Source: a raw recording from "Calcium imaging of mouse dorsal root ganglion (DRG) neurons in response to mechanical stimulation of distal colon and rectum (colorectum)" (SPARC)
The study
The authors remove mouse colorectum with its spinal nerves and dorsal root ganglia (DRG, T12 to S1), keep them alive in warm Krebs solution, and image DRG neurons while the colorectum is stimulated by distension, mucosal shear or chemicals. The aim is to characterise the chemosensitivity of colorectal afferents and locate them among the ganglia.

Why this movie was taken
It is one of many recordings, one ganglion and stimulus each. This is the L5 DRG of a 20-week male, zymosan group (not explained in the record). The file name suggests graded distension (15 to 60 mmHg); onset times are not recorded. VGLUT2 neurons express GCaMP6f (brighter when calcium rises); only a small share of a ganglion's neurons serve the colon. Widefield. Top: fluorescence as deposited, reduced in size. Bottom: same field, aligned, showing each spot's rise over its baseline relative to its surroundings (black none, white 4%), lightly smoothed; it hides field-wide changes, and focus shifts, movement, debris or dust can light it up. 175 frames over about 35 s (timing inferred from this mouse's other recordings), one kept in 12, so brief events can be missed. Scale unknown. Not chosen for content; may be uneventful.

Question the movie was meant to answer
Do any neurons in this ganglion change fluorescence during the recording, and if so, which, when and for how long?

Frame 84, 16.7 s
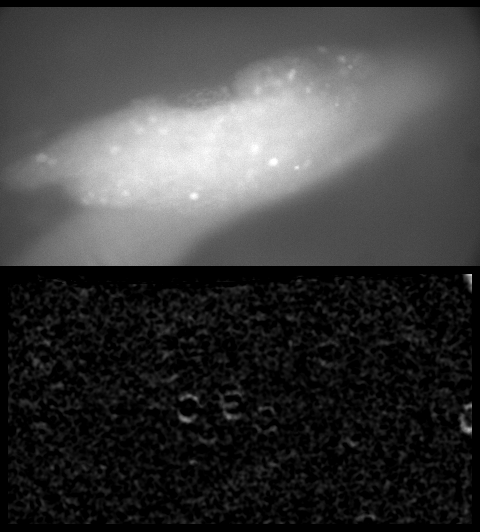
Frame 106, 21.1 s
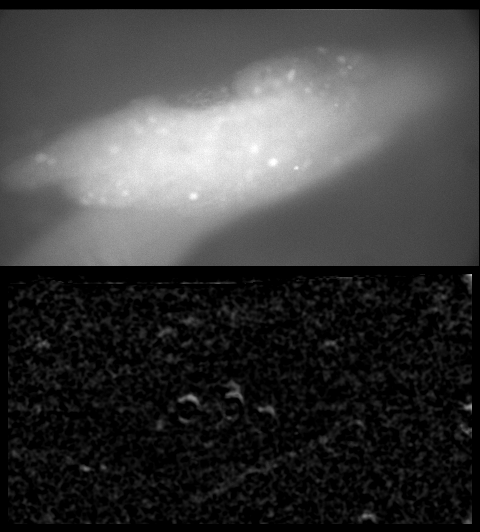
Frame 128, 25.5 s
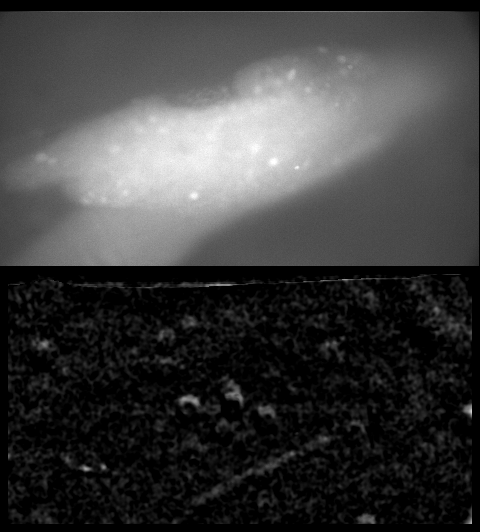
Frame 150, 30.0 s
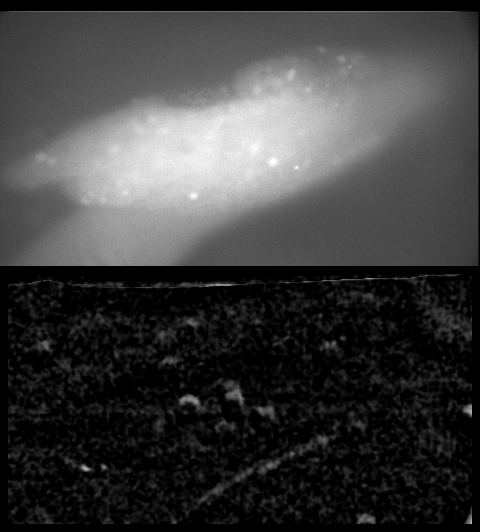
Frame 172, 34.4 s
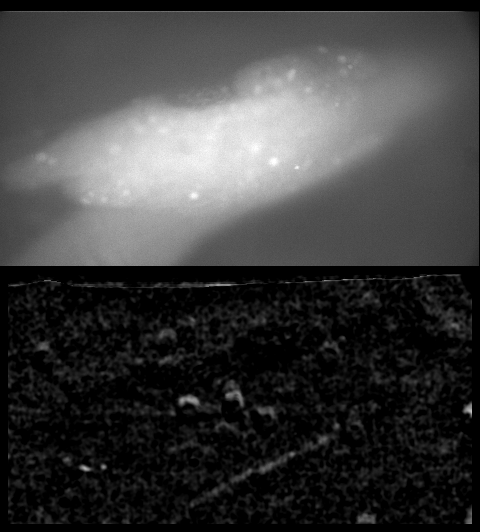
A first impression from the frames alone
An out-of-focus L5 neuron probably shows repeated calcium transients, some with no tissue movement. Seen: the spot is bright at 17.9 s, nearly lost at 19.9 s, bright again at 21.9 to 23.9 s, almost gone by 25.9 to 28.0 s, bright at 29.0 s and gone by 31.0 s. The rises near 21.7 s and 28.6 s start while the tissue is still, and the spot keeps its place without becoming ring-shaped like the dust. Established: GCaMP6f in DRG somata reports bursts as fast rises with decay over a second or so, and out-of-focus background dilutes the relative change. Inference: one neuron fires in separate bouts. L5 holds very few colorectal afferents, so either a rare colonic neuron or a spontaneously active neuron of another target would be of interest, particularly in a zymosan-group animal.

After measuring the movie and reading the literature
One L5 neuron, bouts not tied to stretch onsets
One slightly out-of-focus nerve cell in a mouse L5 sensory ganglion really does light up in at least four bouts, but we could not tie them to the start of gut stretching, and whether the gut drives the cell at all remains untested.

What could not be tested comes first: no nerve block, tracer, gut pressure or valve record shows whether this cell serves the colon or why it fires.

What is seen is one cell. Its unsmoothed local trace is flat for ten seconds, then rises at about 10.3, 17.8, 21.4 and 28.3 s. All four rises exceed every one of 763 control discs, the second only narrowly; two of the four happen in almost still tissue. The spot keeps its place while the tissue slides about eight pixels over the sensor, and its trace is unrelated to residual motion or focus. Some measures were less selective: controls match its half-against-half correlation, a few vary more in the earliest window, and a whole-field onset count failed. The same location brightens by 6% in the Lyr1 shear movie, against at most 0.84% in 318 controls, and is sharper there, 6.4 against 10.8 pixels, as for a cell out of focus in Lyr2.

Processing is unlikely to create this. The trace comes from the deposited fluorescence, not the contrast panel; no successive frames are identical; each event spans many frames. Keeping one frame in 12 can hide brief spikes, so firing rate and onset sharpness cannot be read.

Undoing the alignment recovers a stimulus clock: both L5 distension movies jump near 5, 11.2, 17.7 and 24.1 s, and a saline L6 movie gives matching onsets plus ends near 9.5, 16.1, 22.7 and 29.2 s, fitting the published 5-s steps. The L5 ends are inferred. One of four events starts with a step, and neither timing nor the on/off trace is distinguishable from chance (P = 0.50 and 0.21); four events give little power. A step-following L6 cell passes the on/off test (P = 0.011). The cell is silent in one repeat distension and one of two shear runs, and in the other shear run it rises about 2.4 s before the tissue moves.

Against independence, all four events follow the first step, and a saline L6 cell shows a similar slow profile over the steps (Spearman 0.81, chosen after the fact; shift test P = 0.12), though not the same events. I put stimulus-independent firing at about 50% and indirect drive by distension, such as gut contraction, at 35%. A zymosan effect is untested.

The nearest paper opened, PMC11017743, already reports spontaneous transients in about 10% of control DRG neurons. Only this instance is new. The useful caution is that activity during a stimulus file is not by itself a response.

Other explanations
1. Colorectal afferent driven indirectly by distension, e.g. gut contraction or slow build-up (about 35%). For: slow profile shared with a saline L6 cell, 4 of 4 events after step 1. Against: silent in 1 of 1 repeat distension; fires before shear movement in 1 of 2 shear runs. Untestable here without gut pressure.
2. Ordinary step-locked afferent (about 8%). For: the 17.7 s event; mean signal is higher in steps 3 and 4 (1.48, 1.12%) than in step 1 (-0.06%). Against: the gap after step 3 is brighter still (1.79%); no repeat.
3. Movement, focus, dust or codec artefact (about 3%). For: 2 of 4 events accompany movement. Against: 2 of 4 in still tissue, tissue-locked position, no identical successive frames, bright in another recording.
4. Satellite glia or non-spiking calcium (about 4%). Not tested. For: in Lyr1 shear the signal takes about 13 s to halve. Against: VGLUT2-directed reporter, compact disc.

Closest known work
Nearest: PMC11017743 (opened in part): spontaneous calcium transients in L4 DRG in vivo, about 10% of control neurons and 32% after CFA, mostly blocked by lidocaine. Same kind of event; differs in level, GCaMP6s and in having a nerve block. Left as new: only this instance, in an L5 ganglion attached to the gut, in one file set.
PMC6513768 (opened in part): same type of preparation and indicator; 7 of 791 colorectal afferents in L5, all high-threshold muscular; signal recovers in 1-2 s. Differs: evoked responses.
PMC7991386 (opened in part): same method, evoked only.
PMC7811974 (passages): rat L6/S1 neurons spontaneously active at 0.33 Hz in colitis, none in normal rats.
PMC3791392 (abstract opening only): stretch-activated firing at colonic afferent endings.

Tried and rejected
Motion, focus and brightness and dust do not explain the trace. The Lyr1 distension spot is a second cell, B, about 11 px away, rising near 32 s, about 3 s after the inferred end of step 4. Whole-field onset count rejected as a null because of edge jitter. First width script failed, redone. Two simultaneous cameras thought unlikely: the ring marks match in all four L5 movies. My first submission put stimulus independence at 65%; checks lowered it.

